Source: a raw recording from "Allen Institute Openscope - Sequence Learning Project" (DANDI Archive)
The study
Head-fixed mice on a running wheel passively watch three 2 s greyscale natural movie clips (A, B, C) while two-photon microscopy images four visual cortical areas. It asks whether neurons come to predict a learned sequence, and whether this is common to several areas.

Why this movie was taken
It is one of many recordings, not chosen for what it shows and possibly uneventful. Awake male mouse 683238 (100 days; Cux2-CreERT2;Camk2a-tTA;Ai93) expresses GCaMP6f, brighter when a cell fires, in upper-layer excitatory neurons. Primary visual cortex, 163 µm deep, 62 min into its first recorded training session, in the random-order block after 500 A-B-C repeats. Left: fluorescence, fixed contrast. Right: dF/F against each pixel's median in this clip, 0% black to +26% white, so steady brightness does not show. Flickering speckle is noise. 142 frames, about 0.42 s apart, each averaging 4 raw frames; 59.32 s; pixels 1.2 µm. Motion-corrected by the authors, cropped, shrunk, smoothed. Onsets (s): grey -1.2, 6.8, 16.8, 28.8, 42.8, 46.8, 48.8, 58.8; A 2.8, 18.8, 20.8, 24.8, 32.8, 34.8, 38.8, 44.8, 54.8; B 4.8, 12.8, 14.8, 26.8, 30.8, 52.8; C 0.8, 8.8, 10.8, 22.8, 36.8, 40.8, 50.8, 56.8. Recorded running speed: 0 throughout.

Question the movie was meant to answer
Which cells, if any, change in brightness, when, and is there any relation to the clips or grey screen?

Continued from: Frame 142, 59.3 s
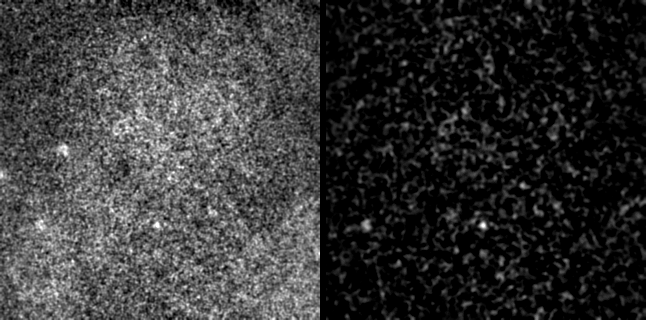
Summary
Layer 2/3 excitatory neurons of primary visual cortex combine thalamic, layer 4, local and feedback input. They fire sparsely, and GCaMP6f turns each spike burst into a calcium signal lasting several hundred milliseconds. Here a mostly quiet sheet was crossed by brief activity in a few neurons or dendrites at a time. One far-side cell was active from grey into C (0.0 to 2.1 s) and again in B (5.9 s); a corner cell fired once, in A (3.4 s). Most signals fell to a third or so within a frame and were gone within a second. Against this background, three cells repeated in one clip only. An upper-half cell fired in A (4.2 to 4.6, 20.6, 21.5 to 22.7, 26.5, 34.5 and 35.3 to 36.2 s). A cell just beyond the centre fired late in B (6.3, 14.3, 16.4, 32.4 and 54.3 s), and a far upper corner cell earlier in B (5.5, 13.5, 15.6, 27.3 and 31.6 s, weakly at 53.4 to 53.9 s). Other cells fired in grey, as at 8.4, 18.1 and 59.3 s. The whole field also changed by about 1%, falling through A and rising during B and early C.

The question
The movie answers this: some cells brighten, most without a consistent relation to the screen, but three are related to a clip. The late-B cell was clearly active 1.5 to 1.6 s into five of six B trials. The corner cell signalled 0.5 to 1.1 s into all six, sometimes weakly. The A cell fired in the first six of nine A trials, from 1.4 to 1.8 s when A followed another stimulus, then stayed silent in the last three. None gave a clear signal in any other condition, apart from the A cell's brief tail after A. Shuffling the trial labels rarely produced such locking anywhere in the field (p below 0.001 for the A cell, 0.003 and 0.014 for the B cells). In this mouse's V1 recording two days later, in A-B-C order, the same three places were active in the same clips at similar moments. Two lower-edge structures favoured A weakly, and a near-side structure may favour C (five of eight trials). No cell was reliably tied to grey. The corner cell's early-A burst, the central cell's C burst (1.7 s) and the 5.9 s pair in B did not recur at the same moments in later trials of the same clip.

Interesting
1. The A cell fired earlier in the second A of both A-A pairs (from 21.5 and 35.3 s) than in other A trials. A repeated A breaks the learned order, so this could be surprise, but carry-over from the first A is as likely. The cell also fires when A follows C, as trained, so surprise is not required. Another study of V1 layer 2/3 found no response to an unexpected substitution after sequence training (PMC10849505). My confidence in a surprise effect is low; comparing A-A with C-A and B-A across the whole block would test it.

2. The A cell answered six A trials and then none of three, although imaging stayed stable and the mouse never ran. Other work finds that V1 responses to natural movies are sparse episodes with stable timing and changing size (PMC8397750). Adaptation or arousal may explain the loss; pupil tracking over the whole block could separate them. I am confident of the silence, not its cause.

3. The field dimmed through all nine A trials and brightened by mid-clip in all six B and all eight C trials, more consistently than expected by chance. The change was larger where tissue was brighter, which fits neuropil calcium better than stray screen light, and the steady structures kept their position and sharpness, so focus is unlikely. Slow drifts, as in grey around 47.5 s, add to it. My confidence that it is neural is moderate; recording a region without GCaMP would settle it.

